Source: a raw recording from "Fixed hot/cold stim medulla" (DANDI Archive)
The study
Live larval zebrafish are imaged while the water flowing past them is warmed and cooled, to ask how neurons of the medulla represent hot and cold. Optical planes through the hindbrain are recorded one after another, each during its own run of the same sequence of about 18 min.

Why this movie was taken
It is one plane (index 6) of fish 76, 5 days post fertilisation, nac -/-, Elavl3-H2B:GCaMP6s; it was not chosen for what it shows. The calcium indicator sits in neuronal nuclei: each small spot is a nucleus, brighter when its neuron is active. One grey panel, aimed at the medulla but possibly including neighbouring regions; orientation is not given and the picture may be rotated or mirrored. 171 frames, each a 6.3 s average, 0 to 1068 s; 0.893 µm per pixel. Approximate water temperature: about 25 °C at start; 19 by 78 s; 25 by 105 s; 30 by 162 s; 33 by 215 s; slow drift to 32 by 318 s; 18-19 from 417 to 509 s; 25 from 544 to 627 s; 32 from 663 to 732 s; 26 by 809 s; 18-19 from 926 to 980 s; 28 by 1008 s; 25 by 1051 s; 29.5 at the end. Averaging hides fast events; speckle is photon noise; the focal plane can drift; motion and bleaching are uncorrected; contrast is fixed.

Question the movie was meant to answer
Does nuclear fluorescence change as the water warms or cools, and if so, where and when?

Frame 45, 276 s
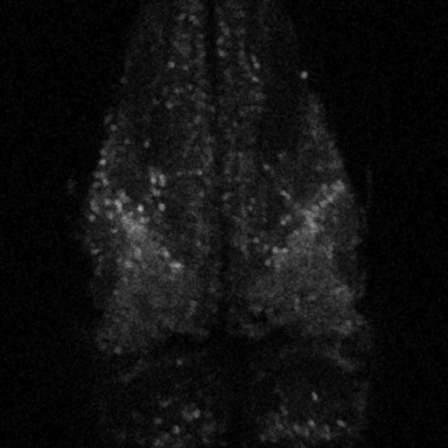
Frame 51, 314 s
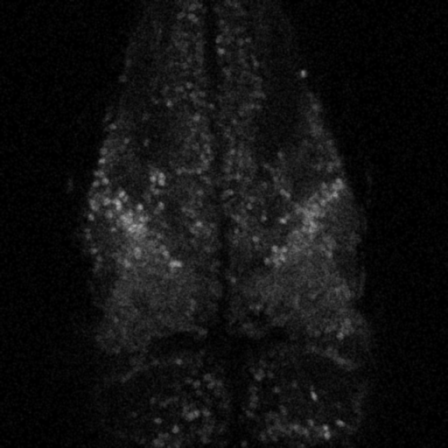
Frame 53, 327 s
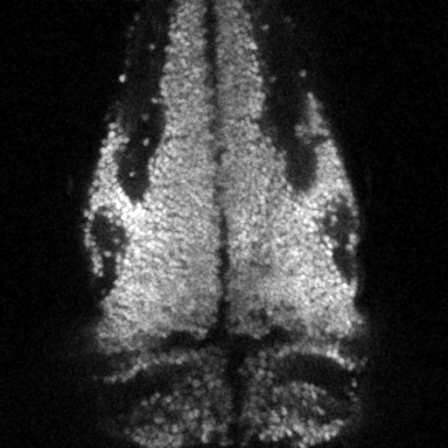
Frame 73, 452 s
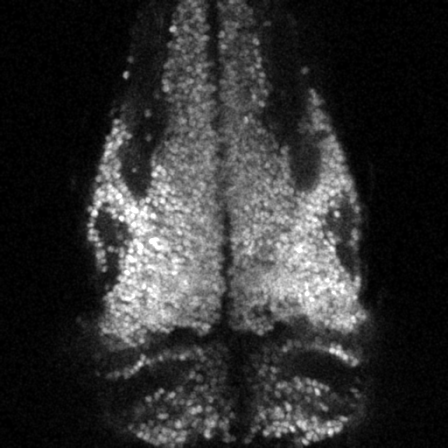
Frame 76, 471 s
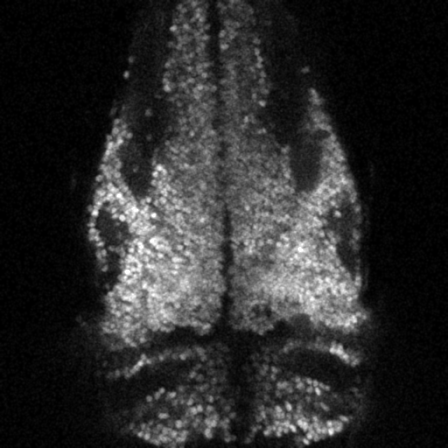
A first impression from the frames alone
Tectal neurons brighten before the hindbrain floods, so the event may start outside the imaged hindbrain. Notes: tectal nuclei near the midline rose from 308 s and gained about 60% by 314 s, while the dense hindbrain fields hardly changed; at 320 s the tectum was furthest along. The second surge was preceded by rising tectal and scattered medullary activity together at 678-691 s. Inference: the tectum, or an unseen rostral region driving it, may be the initiation site. A run-up lasting several frames suggests growing network excitability rather than an instantaneous event.

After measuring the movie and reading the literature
Warm-water brain surges recruit regions in varying order
In one larval fish, warm water was accompanied by four surges of signal through nearly all visible neurons; nuclei in front of the hindbrain clearly led two of them, tied in one, and lagged in bulk in one that swept forward from the back of the hindbrain, so the place where the surges start is not settled.

What cannot be tested comes first: unaveraged frames and other depths were not available, so no origin can be proved, and cause is untested. All surges come from one fish.

The first reader saw nuclei ahead of the hindbrain brighten before the first surge. That is confirmed. At frames 49-51 the midline rostral nuclei gained 18, 28 and 73% while the dense hindbrain gained 4-7%. Relative to each group's own later rise they stood at 0.116 against 0.008 at frame 51, with separate bootstrap intervals; 21 of 118 rostral nuclei but 17 of 575 others had passed threshold. Drift was smooth. A rise alone predicts little: these nuclei gained 47% at frame 37 with no surge, and the same image region of plane 4 gained 70% in cold water without one.

The inference that the tectum starts the surges is only partly supported. A run-up over several frames exists before both surges of this movie. A fixed rostral start does not hold up across the four surges seen in planes 6 and 9. The rostral block clearly leads 2 of 4. In the second surge of plane 6, medullary nuclei rise first and half-rise is a tie; 5 of 118 rostral nuclei are early, against 24 of 215 in the mid-medulla. Early cells barely overlap between surges (5 shared, 2.5 expected), although rostral nuclei re-rank similarly just before onset (rho 0.62).

In the second surge of plane 9, the caudal strip reached 0.75 of its rise while the rostral hindbrain was at 0.02 and the rostral block at 0.10. A front then moved forward at about 22-27 um/s in two near-midline strips. One frame earlier, however, caudal and rostral groups had risen equally (0.034 and 0.033), and rostral patches passed 15% before the adjoining hindbrain. A small rostral seed cannot be excluded.

Averaging over 6.3 s makes differences of less than a frame unreliable; it would not create a two-frame lead or a front lasting more than a frame. One plane at a time may miss the true origin. 'Tectal' itself is an unverified label.

Three other movies of the five opened come from planes or fish that differ in framing, and all four non-surging movies show no such event; 0 of 2 other fish surged.

Published PTZ work already describes a sensitive tectum, a proposed midbrain hub and a caudo-rostral wave (PMC9139036), and a conserved anterior-first order (PMC6424556). What is left is a case during warming with varying order, in one fish. Seizure and spreading depolarisation remain undecided.

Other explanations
1. Rostral block is the fixed initiator. For: clear lead in 2 of 4; rostral nuclei re-rank similarly at frames 52/111 (rho 0.62); equal early rise in plane 9 second surge at frame 106. Against: bulk caudal-first recruitment there; medulla earlier in plane 6 second. 0.2.
2. An unseen trigger (other depth, forebrain, spinal cord, systemic failure) enters the imaged plane by varying routes. For: single planes sample little; the plane 9 front enters at the caudal edge. Neither shown nor excluded. 0.5, compatible with the best reading.
3. Rostral rise is an ordinary warm, motor or visual response that happens to come before. For: +47% without a surge at frame 37; +70% in plane 4; in plane 9 a rostral ramp (0.06, 0.08, 0.11) runs over frames 32-34 during warming. Against: frame 51 exceeds the other warm-window rises of plane 6 and runs on into the surge. 0.25.
4. Averaging, focus or normalisation. For: frame 52 and frame 107 of plane 9 may mix before and after; low rostral baseline inflates percentages. Against: bootstrap separation already at frame 51, smooth drift. 0.1. Rivals are not exclusive.

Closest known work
NEAREST: PMC9139036 (opened, passages). Nuclear GCaMP6s, PTZ seizures in larval zebrafish; optic tectum most sensitive, midbrain proposed as epileptogenic hub, ictal activity described as a caudo-rostral ictal wave; cites Diaz Verdugo for the largest preictal change in tectum. Same: midbrain pre-surge activity and a caudal-to-rostral wave. Differs: drug, not warm water.
PMC6424556 (opened): PTZ, 30 events in 7 larvae, telencephalon first, conserved anterior-to-posterior order. Differs: fast, drug, whole brain; here order varies.
PMC5583756 (opened): cardiac arrest gives a calcium wave from hindbrain to midbrain to telencephalon. Resembles plane 9 second surge; differs in trigger and in that our signal falls back.
PMC12308358 (opened): trout lose visually evoked responses at CTmax; cites Andreassen 2022 on larval zebrafish calcium activity near CTmax. Andreassen (PMC9522358) could not be opened and could contain the closest precedent.
PMC5465210 (opened): PTZ mapping, tectum, cerebellum and medulla more affected than telencephalon.
PMC9035526 (abstract only): mouse colliculus and brainstem spreading depolarisation.
LEFT AS NEW: only that recruitment order differs between surges during warming, in 1 fish and 4 surges.

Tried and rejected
Focus jump or motion: smooth shifts. Saturation in the main movie: only from frame 53; plane 9 not checked for saturation. Cooling as cause: rise precedes 318 s. Same cells start both surges: 5 shared, 2.5 expected. My earlier 'three of four' count of rostral leads: withdrawn, since plane 6 second is a tie (111.65 vs 111.66). 'Plane 9 second starts unmistakably caudally': narrowed to bulk recruitment, because frame 106 is equal. Wave direction in plane 6: half-rise spread under about half a frame, not resolvable. Averaging: each frame pools 15 raw frames (6.3 s), and H2B:GCaMP6s is slow; averaging could blur or reorder differences below one frame (so plane 6 half-rise order is not used), but it cannot by itself make a region brighten two frames early or make a front spread over more than one frame. A single optical plane could hide an origin at another depth.

